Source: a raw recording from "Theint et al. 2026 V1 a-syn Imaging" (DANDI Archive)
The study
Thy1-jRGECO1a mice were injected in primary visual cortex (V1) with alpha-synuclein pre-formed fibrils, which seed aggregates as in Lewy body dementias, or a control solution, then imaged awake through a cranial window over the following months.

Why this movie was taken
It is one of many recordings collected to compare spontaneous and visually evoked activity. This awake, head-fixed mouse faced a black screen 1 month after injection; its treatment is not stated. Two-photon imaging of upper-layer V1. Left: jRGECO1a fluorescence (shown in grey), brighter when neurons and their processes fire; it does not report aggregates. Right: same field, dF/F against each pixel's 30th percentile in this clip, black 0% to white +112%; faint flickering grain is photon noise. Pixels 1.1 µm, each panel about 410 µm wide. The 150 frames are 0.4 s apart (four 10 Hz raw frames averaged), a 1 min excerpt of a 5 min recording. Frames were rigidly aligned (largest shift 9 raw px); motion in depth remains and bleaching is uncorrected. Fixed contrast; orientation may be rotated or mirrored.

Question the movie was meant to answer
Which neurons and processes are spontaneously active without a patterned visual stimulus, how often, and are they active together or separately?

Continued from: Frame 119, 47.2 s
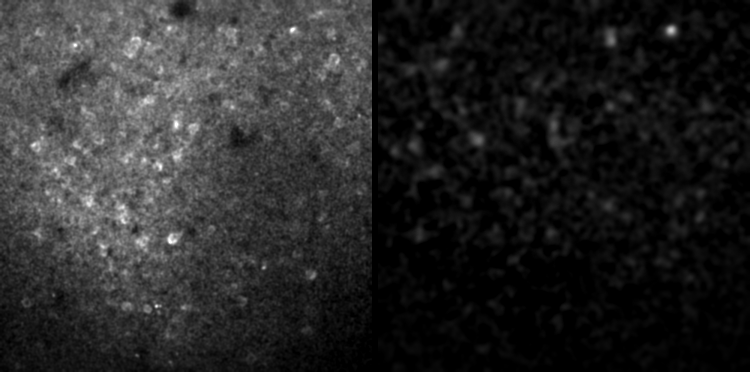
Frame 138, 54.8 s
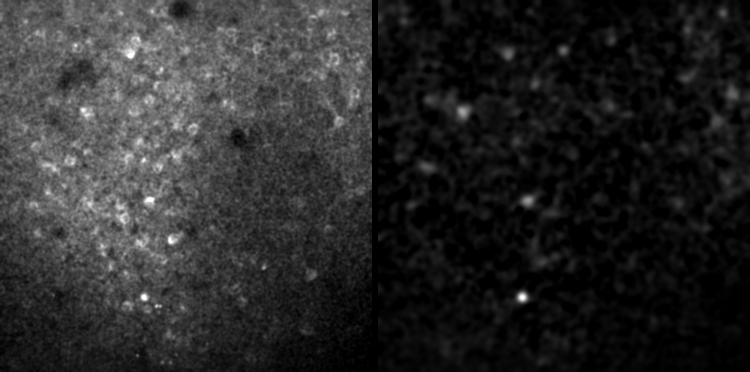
The network returns to near silence, fires a few cells separately, then recruits a scattered group together. The modest lift at 47.2 s is gone by 47.6 s, when almost nothing stands out, so any shared input was brief. At 49.6 s one central-cluster cell and one upper-right soma brighten. That upper-right soma is quiet at 51.2 s and active at the same place at 53.6 s, suggesting that it reaches threshold repeatedly. Between these, at 51.6 s, a different upper-right cell nears the top of the scale and steps down over two frames, the strongest single response since the 47.2 s lift.

From 54.4 s a low soma rises in place and at 54.8 s becomes the strongest source, alongside a central cell, an upper-left cell and weaker upper cells. Neuropil rises only slightly, so this is not another field-wide wave; sparse recurrent drive could link the cells, or they may coincide by chance. The central cell was weakly raised at 52.4 s, and the low cell had fired at 17.6–18.4 s, favouring recurrent firing. Nearby rings blur slightly and a ringed soma with processes stands out at the right, so a small depth movement may add to the weaker sources.

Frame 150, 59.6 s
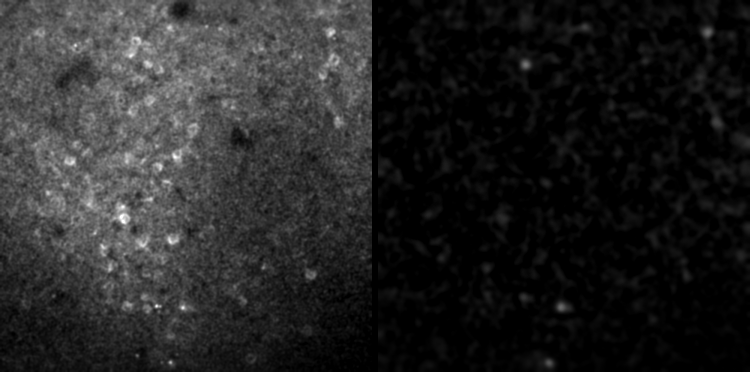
The network ends the clip in its sparse state. The low soma and the upper-left cell of the 54.8 s group fall to about half by 55.2 s and are nearly gone by 55.6 s, and the central cell lasts a little longer. By 56.0–56.4 s neuropil is at its lowest and almost nothing stands out. The low soma fades where it rose, rising and falling over about a second, which fits firing; it has little resting outline to lose.

At 57.2 s neuropil lifts slightly and a strong upper-right soma, the one that fired at 51.6 s, brightens with a left-margin cell and two weaker upper sources; all fade by 58.0 s. The left-margin cell was already a visible ring with little dF/F, which favours firing. A different central cell follows at 58.0 s, and the 54.8 s central cell returns weakly at 58.8 s, supporting recurrent firing. At 59.6 s an upper cell and a low cell, also faintly raised at 58.0 s, lead over quiet neuropil.

Across this minute, separate, changing activity predominates after the first 25 s. Strong shared rises cluster before then; tissue movement accompanies several of them, though not clearly the one at 16.4 s.

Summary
Mainly excitatory V1 neurons receive recurrent, thalamic and arousal-related input. When they spike, calcium enters and jRGECO1a brightens. In this minute the network alternated between sparse firing and brief shared rises in neuropil. A few cells were active at the start, then neuropil rose across the labelled field at 2.4–3.6, 4.8–5.2, 15.2, 16.4, 17.6–18.4 and 23.6 s. Most rises subsided within about a second, and largely different cells stood out in each. Because this sensor halves in about 0.1–0.2 s in such mice (PMC6181368), plateaus and declines spread over several frames mean continued spiking. The most convincing firing therefore came from the central-pair cell (0.4–1.6, 17.6–20.0, 21.2 s), an upper-left soma (17.6–19.6 s), the lower soma (17.6–18.4 s) and the left-side cell (23.2–24.8 s). From about 25 s the network was sparse, yet single cells still fired strongly, as at 25.2, 40.4, 41.6, 51.6 and 54.8 s. Resting brightness changed by only about 1%, so bleaching does not explain the later quiet.

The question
Partly answered. Individual neurons are clearly active without patterned input. Of roughly 110 sources that rose clearly above their surroundings, just over half did so once in the minute and the rest two to six times; the central-pair cell recurred most. After 25 s about 0.7 sources were active at a time, and the largest group, four at 54.8 s, is no more than chance alignment would give. In the strong rises 7 to 20 were active together, at several moments more than chance predicts. Resting somata changed outline during the rises at 2.4–3.6, 5.2 and 17.6–18.8 s, so depth movement inflates those counts. At 16.4 s they barely changed while 12 sources rose together, the best evidence for true co-activity. Processes are weakly resolved, the best being the one beside the left-side cell at 23.6 s. One minute cannot give stable firing rates or reveal treatment effects.

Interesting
1. The left-side cell and a low cell are both strong at 23.2 s, before neuropil peaks at 23.6 s, and the left-side cell was also active at 0.0–0.4 s. They may receive especially strong shared input. Confidence is low, from one such lead. Lag analysis over the full recording would test it; holographic stimulation could test whether they drive others.

2. Strong shared rises cluster before 25 s, several with depth movement, then stop while the tissue becomes stable. A change from active to quiet behaviour could explain both. Yet in darkness running has little overall effect on V1 excitatory cells (PMC5030095, PMC5946730), so running alone may not suffice; a black screen is not full darkness. I am confident in the clustering, less in the cause. Pupil and running records, with fast volumetric imaging and a calcium-independent green label, would separate state from movement.

3. A lower soma stays bright throughout and shows little dF/F after 25 s, though it rose to about 55% at 2.4–3.6 s. It could express more sensor, or carry unresponsive jRGECO1a in lysosomes, which raises resting brightness and blunts responses (PMC4846379). The brightness is clear, the cause unknown. High-resolution imaging for bright puncta, a calcium-independent reference and visual stimulation would distinguish these.

